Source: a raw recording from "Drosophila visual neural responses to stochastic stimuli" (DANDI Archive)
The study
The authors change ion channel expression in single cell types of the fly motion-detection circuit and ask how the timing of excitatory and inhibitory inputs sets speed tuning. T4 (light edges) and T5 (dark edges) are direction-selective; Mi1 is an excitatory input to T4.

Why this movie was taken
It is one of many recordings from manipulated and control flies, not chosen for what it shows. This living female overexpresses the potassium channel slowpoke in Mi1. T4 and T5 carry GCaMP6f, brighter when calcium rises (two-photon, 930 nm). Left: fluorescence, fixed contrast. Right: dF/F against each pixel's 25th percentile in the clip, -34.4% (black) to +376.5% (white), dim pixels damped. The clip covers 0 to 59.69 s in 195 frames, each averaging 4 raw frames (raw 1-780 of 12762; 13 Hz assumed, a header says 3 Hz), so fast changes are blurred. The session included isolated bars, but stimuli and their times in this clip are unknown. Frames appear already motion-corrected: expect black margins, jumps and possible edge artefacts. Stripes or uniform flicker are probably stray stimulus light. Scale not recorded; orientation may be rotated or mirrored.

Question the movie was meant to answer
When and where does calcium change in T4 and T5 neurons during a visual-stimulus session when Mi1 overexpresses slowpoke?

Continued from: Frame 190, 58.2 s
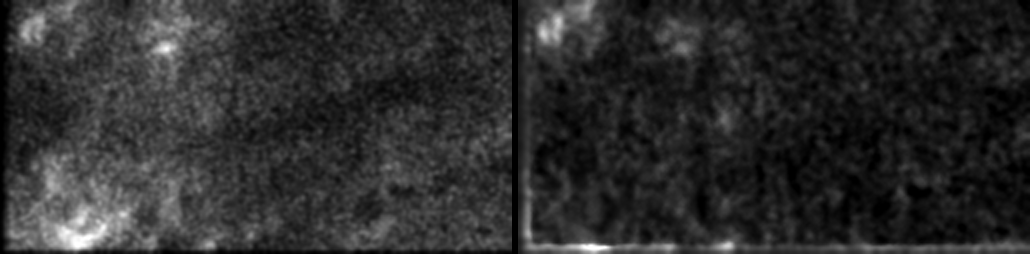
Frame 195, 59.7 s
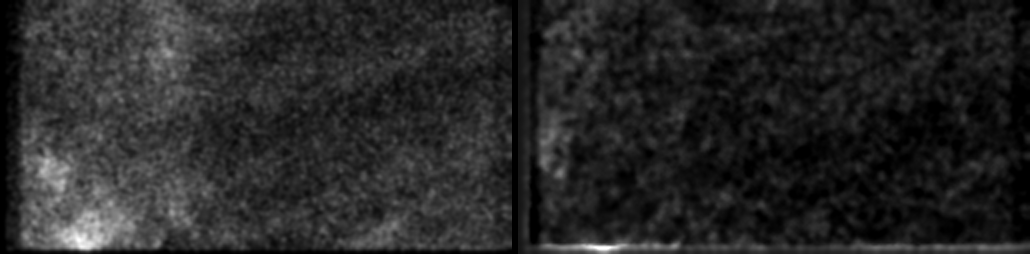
T4/T5 neurites return to near-baseline calcium within about a second after a last, spatially limited response. The compact group at the cluster's end stays active at 58.5 s, loses half its calcium by 58.8 s and is near baseline at 59.1 s; one small spot returns briefly at 59.4 s. Between the upright neurites and the dark band, a diffuse patch rises at 58.5 s, persists at 58.8 s and is nearly gone by 59.1 s.

The rises are short enough to fit GCaMP6f decaying after brief drive, and no clear front travels along the tissue. In all five other flies examined from the dataset, controls among them, calcium also rises between about 57 and 60 s, so this response is more likely visually evoked than spontaneous. Because the dense cluster stays bright and curved while the compact group fades, that group's rise was more probably a real calcium transient than I suggested at 58.2 s.

The last faint elevation beside the cluster is less secure: it appears as the margin jumps inward and the cluster changes shape, so movement or refocusing could produce it.

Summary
T4 and T5 neurons detect local motion of light and dark edges by combining differently timed inputs from neighbouring columns. In this fly extra slowpoke probably shortens Mi1 depolarisation, altering excitation to T4.

Calcium activity alternated between weak, scattered sites and four travelling fronts. Local bouts gave way to a wider rise at 9-10 s. Fronts then ran outward, away from the dense cluster, at about 11.5-13.8 and 23.5-25.3 s, and inward at about 32-34.8 and 44.5-46.8 s. Each crossed the visible tissue in roughly 2 s, with calcium falling behind it, as expected if an edge crossed retinotopic columns and GCaMP6f decayed afterwards. The first outward front was strongest in a deeper row of neurites, whereas both inward fronts were strongest in the row beside the dark band; the second outward front drew in both rows. Between fronts, small sites waxed and waned for seconds without advancing. A last local response came at 57.5-59 s. Focal changes probably altered several shapes and amplitudes.

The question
The movie answers this in part. It shows when and where calcium changed: in the deeper row at 12-13.5 s, in both rows at 24-25 s, and in the border row at 32.6-34 and 45-46.5 s, with weaker activity at the column, far end and across the band. The frames at 12.6, 33.2 and 45.2 s show the two rows best; 21.2 s shows weak column activity, and 59.7 s shows mostly quiet tissue. Although stimulus times are not stored, two other slowpoke flies and three control flies show strong activity at much the same times and in the same directions, so the fronts are almost certainly visually evoked. Controls show the same pattern, so slowpoke did not abolish it. A subtler change in timing or amplitude cannot be judged from single clips with unknown speeds, and T4 cannot be separated from T5. Durations assume 13 Hz; at the header's 3 Hz they would be over four times longer.

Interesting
1. Direction of travel went with the row that responded. Neurites in the deeper row rose about 2.5 times as much as the border row in the first outward front, and the border row rose about three to five times as much as the deeper one in the inward fronts. Neighbouring lobula plate layers of opposite preference would explain this, as layers 1 and 2 carry front-to-back and back-to-front signals (PMC5582866). The segregation is fairly certain, less so for the second outward front, where the rows were nearly equal. Known stimulus directions and layer-specific driver lines would test it.

2. An arch of far-end neurites in the deeper row stayed active long after a front had passed, roughly halving in three seconds from 25.2 s, and became weakly active again from 48.6 to 56.9 s. Sustained input or spontaneous firing would outlast GCaMP6f in this way. Confidence is moderate: focus looked stable at 25-31 s but less so later, and the frame rate is disputed. Darkness recordings with a calcium-independent reference fluorophore would help.

3. Activity was shared across flies. In all six, including three controls, the order of recruitment ran one way near 12 and 25 s and the other way near 33 and 46 s. This could come from one common stimulus sequence. Confidence is high for shared timing but low for what was shown. With the stimulus log, front speed and response width could be compared between slowpoke and control flies to test for a change in speed tuning.

